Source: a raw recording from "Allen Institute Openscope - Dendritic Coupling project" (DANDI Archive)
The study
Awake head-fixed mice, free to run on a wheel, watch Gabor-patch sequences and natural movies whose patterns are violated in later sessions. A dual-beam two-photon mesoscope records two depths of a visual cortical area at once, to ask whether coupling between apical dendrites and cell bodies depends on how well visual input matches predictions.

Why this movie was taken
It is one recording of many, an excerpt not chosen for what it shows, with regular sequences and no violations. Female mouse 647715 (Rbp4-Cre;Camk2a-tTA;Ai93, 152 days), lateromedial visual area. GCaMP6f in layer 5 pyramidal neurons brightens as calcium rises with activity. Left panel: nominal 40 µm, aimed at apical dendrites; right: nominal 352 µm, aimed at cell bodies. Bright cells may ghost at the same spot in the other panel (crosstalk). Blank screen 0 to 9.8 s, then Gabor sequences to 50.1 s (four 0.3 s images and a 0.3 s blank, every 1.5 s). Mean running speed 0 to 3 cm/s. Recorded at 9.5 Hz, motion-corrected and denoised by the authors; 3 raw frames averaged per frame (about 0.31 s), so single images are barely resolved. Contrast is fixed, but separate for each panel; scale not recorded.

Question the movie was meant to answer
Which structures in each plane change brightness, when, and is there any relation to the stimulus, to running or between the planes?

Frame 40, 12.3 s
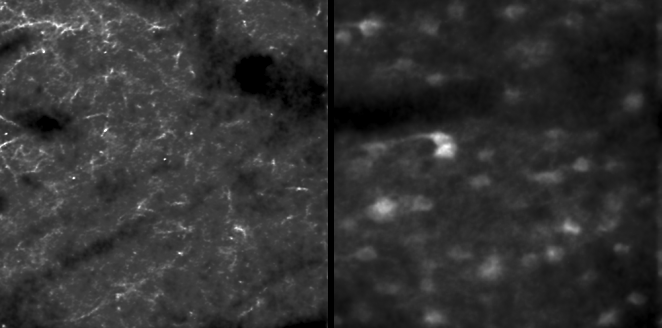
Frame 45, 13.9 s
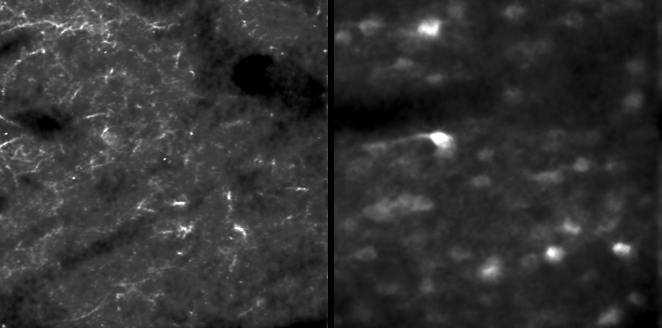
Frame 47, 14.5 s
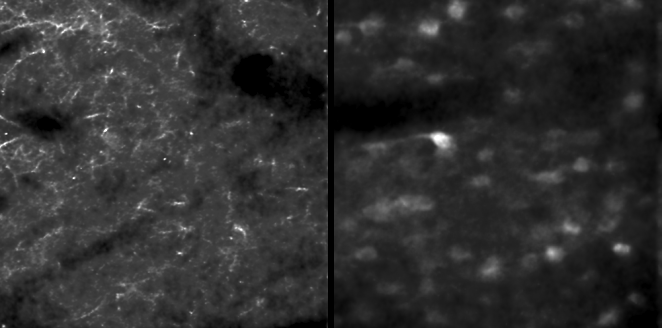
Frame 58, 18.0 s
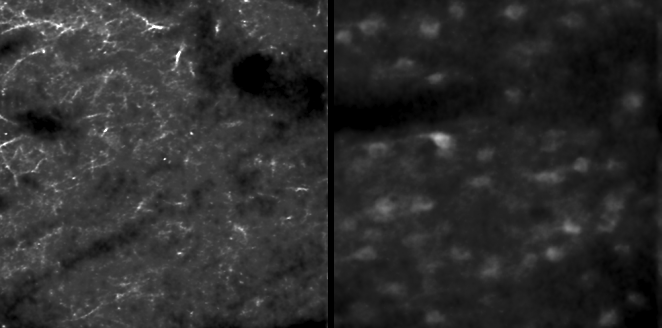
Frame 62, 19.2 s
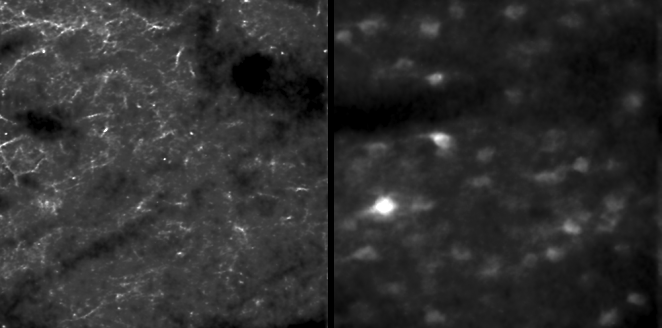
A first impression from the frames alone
Somatic processes share one direction, toward the edge where the matched looped dendrite lies: an oblique plane could explain the missing soma partners. Seen: when somata fill with signal, their attached processes point the same general way. This holds for the vessel-side cell (12.6 s), the cluster cell (19.2 and 47.0 s), the triangular cell (20.5 to 22.4 s) and apparently the cell that saturates at 21.4 s. That is also the direction from the last soma to the looped dendrite, its probable partner. Established: apical dendrites in a region run roughly parallel, and a plane cut obliquely shows their first stretch lying sideways. Inference: the apical axis is tilted across the field, so tufts are displaced sideways from their somata by a large part of its width. Most other recurring dendrites would then belong to somata beyond the opposite edge. This would explain why the upper-vessel tuft and the 14.2/49.2 s pair have no steady somatic partner, without isolated dendritic spikes. The notes mention unfilmed somata but not this geometry. Basal dendrites and chance alignment remain possible.

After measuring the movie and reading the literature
Leaning neurons: dendrites displaced sideways from cell bodies
In one mouse, two neurons whose shallow branches could be identified by shared activity had those branches about 230 pixels (most of the image width) to the same side of their cell bodies, and in one recording the few visible stalks pointed to that side too.

Limits first. No z-stack or full session could be used, so oblique geometry as a cause is untested, and a lean shared by the whole field is not established: permuting soma positions gives p 0.49 to 0.92 in the three movies of this mouse and 0.053 for the pooled peak.

A layer 5 cell sends one thick apical dendrite to the surface. Viewed obliquely, its tuft appears displaced from its soma. The first reader inferred this from somatic processes sharing one direction.

The processes are real but fewer than stated. Of 22 somata, 6 have a ridge of at least 25 px to the left, none right, up or down, stable across thresholds at 5-7 to 0. Nine of twelve repeatable directions lie within 30 degrees of left, but the Rayleigh test misses significance (p 0.057). Sixteen somata show nothing long, the cluster cell is equivocal, and the length bias does not repeat in the other five movies. Individual cells repeat in part: vessel-side, loop and triangular cells each point left again on one other day, while two cells point right in 15984628.

The soma-dendrite matching is firmer. In the main movie the loop shares one event with the soma. On the next day, each half of the recording independently picks the same loop spot; held-out correlations are 0.73 and 0.74 against null maxima below 0.39, and 10 of 12 somatic events match. Deep signal there is negligible, so it is not crosstalk. In the third session the same pair passes a local test but fails held-out prediction. That session yields a second neuron, picked at the same spot by both halves (held-out 0.82 and 0.94), though from two events only. Offsets are about -239, +6 and -233, +61 px. A third candidate is ambiguous.

Could processing create this? Three-frame averaging and the authors' denoising could make unrelated events look simultaneous or smooth neighbouring pixels, but should not link spots 230 px apart over ten separate events (inference; raw data not examined). Projection and scan smear are unlikely, since puncta are round. The 50 s excerpt does limit power: many cells fire once, and lack of a partner proves little. Beam misalignment is not excluded by same-pixel crosstalk.

Does the lean explain orphan dendrites? Only weakly. Partnered clusters are 4/18 near the left edge against 3/53 elsewhere (p 0.064), yet 14 of 18 within reach have none. The upper-vessel tuft and the 14.2/49.2 s pair lack significant partners, compatible with off-field somata but also with other causes.

The nearest paper opened, PMC11136495, already treats cortical curvature and head rotation as mesoscope problems. What remains new is a measured offset for two neurons in one LM field: useful as a matching caution, ordinary as biology.

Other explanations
(a) Two individually slanted or wide-tufted neurons, no field-wide tilt. For: n = 2 neurons, dy differs by 55 px, permutation tests above not significant. Against: same dx, and 6 to 0 one-sided processes in the main movie. About 0.2.
(b) The two beams are laterally misaligned. Same-pixel crosstalk cannot exclude it, since temporal bleed lands on the same scan pixel wherever the beams are. Untested here. Against (inference): about 270 um would be very large, and process direction is independent evidence. About 0.05 as main cause.
(c) Network synchrony instead of identity. Real for other matches (e.g. frame 119 in 15984628). For the loop <0.03 (held-out, 10 of 12 events); for the second pair about 0.15 (two events).
(d) Basal dendrites or neighbouring somata make the processes. For: 16 of 22 somata show none >=25 px; no repeat of the length bias in other movies. Against: 6 left, 0 elsewhere. About 0.2 for some cells. The vessel-side cell's process, about 75 px by eye, is longer than a uniform tilt predicts for a thin section and may bend round the vessel (inference).
(e) Scan or motion smear: about 0.03 (round puncta). 
(f) Unpartnered dendrites belong to unfilmed or inactive cells near by, or are isolated tuft events: not excluded. Partnered clusters 4/18 at x<93 against 3/53 elsewhere (p 0.064); 14 of 18 within reach still lack a partner.

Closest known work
Nearest opened: PMC11136495 (passages read). Same: mesoscope; states that cortical curvature, especially mediolateral, is a significant problem in wide fields and that head (22.5 deg) or objective (+/-20 deg) is rotated to be orthogonal to lateral cortex; axial PSF 4.25 um. Differs: no soma-tuft offset. Left as new: a measured offset of about 230 px for 2 neurons in one LM field.
PMC6974354 (passages read). Same: L5 soma, trunk and tuft imaging in mouse V1, high coupling. Differs: passages found by keyword contain no lateral offset.
PMC10860604 (passages read). Same: Allen OpenScope paradigm; names as a limitation that somata and distal dendrites were not the same neurons. Differs: no geometry.
PMC10192216 (passages read): data descriptor for that earlier set; nothing on tilt in the passages read.
PMC10244179 (not opened, abstract): LM feedback and active dendrites in V1, not geometry.
That apical dendrites run radially, so an oblique view displaces tuft from soma, is established knowledge.

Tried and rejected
First polar analysis counted process fragments as somata: R 0.21, p 0.35; de-duplicated in a check, still p 0.057. In the same analysis 15984580 (R 0.66, n 3, p 0.27) and 15984628 (R 0.23, n 10, p 0.58) were not significant.
First cross-plane correlation was dominated by same-pixel crosstalk (r up to 0.8, a positive control that the method detects real coupling) and by zero-variance pixels; redone with same-pixel deep signal regressed out.
The time-shift null made a leftward window look overwhelming in 5 of 6 movies; permuting soma positions removed it, so it is not evidence.
Apparent leftward pairs in other mice (-172, -141, -208) are single-event matches amid synchronous activity. Left-mass p was 0.047 in 15984370, 0.67 in 15983666 and 0.23 in 15984844, not corrected for multiple movies.
Same seven process cells on the other two days: vessel-side cell points left in 15984580 (180); triangular cell left in 15984628 (160, both halves); loop cell left in 15984628 (190, both halves); y228 x236 left in 15984628 (180). But y63 x68 reads 10 and y26 x31 reads 0 in 15984628, and several sites are inactive.
No significant soma partner for the upper-vessel tuft (r 0.25, p 0.65) or the 14.2/49.2 s pair (r 0.52, p 0.14; r 0.58, p 0.15) in the main movie.

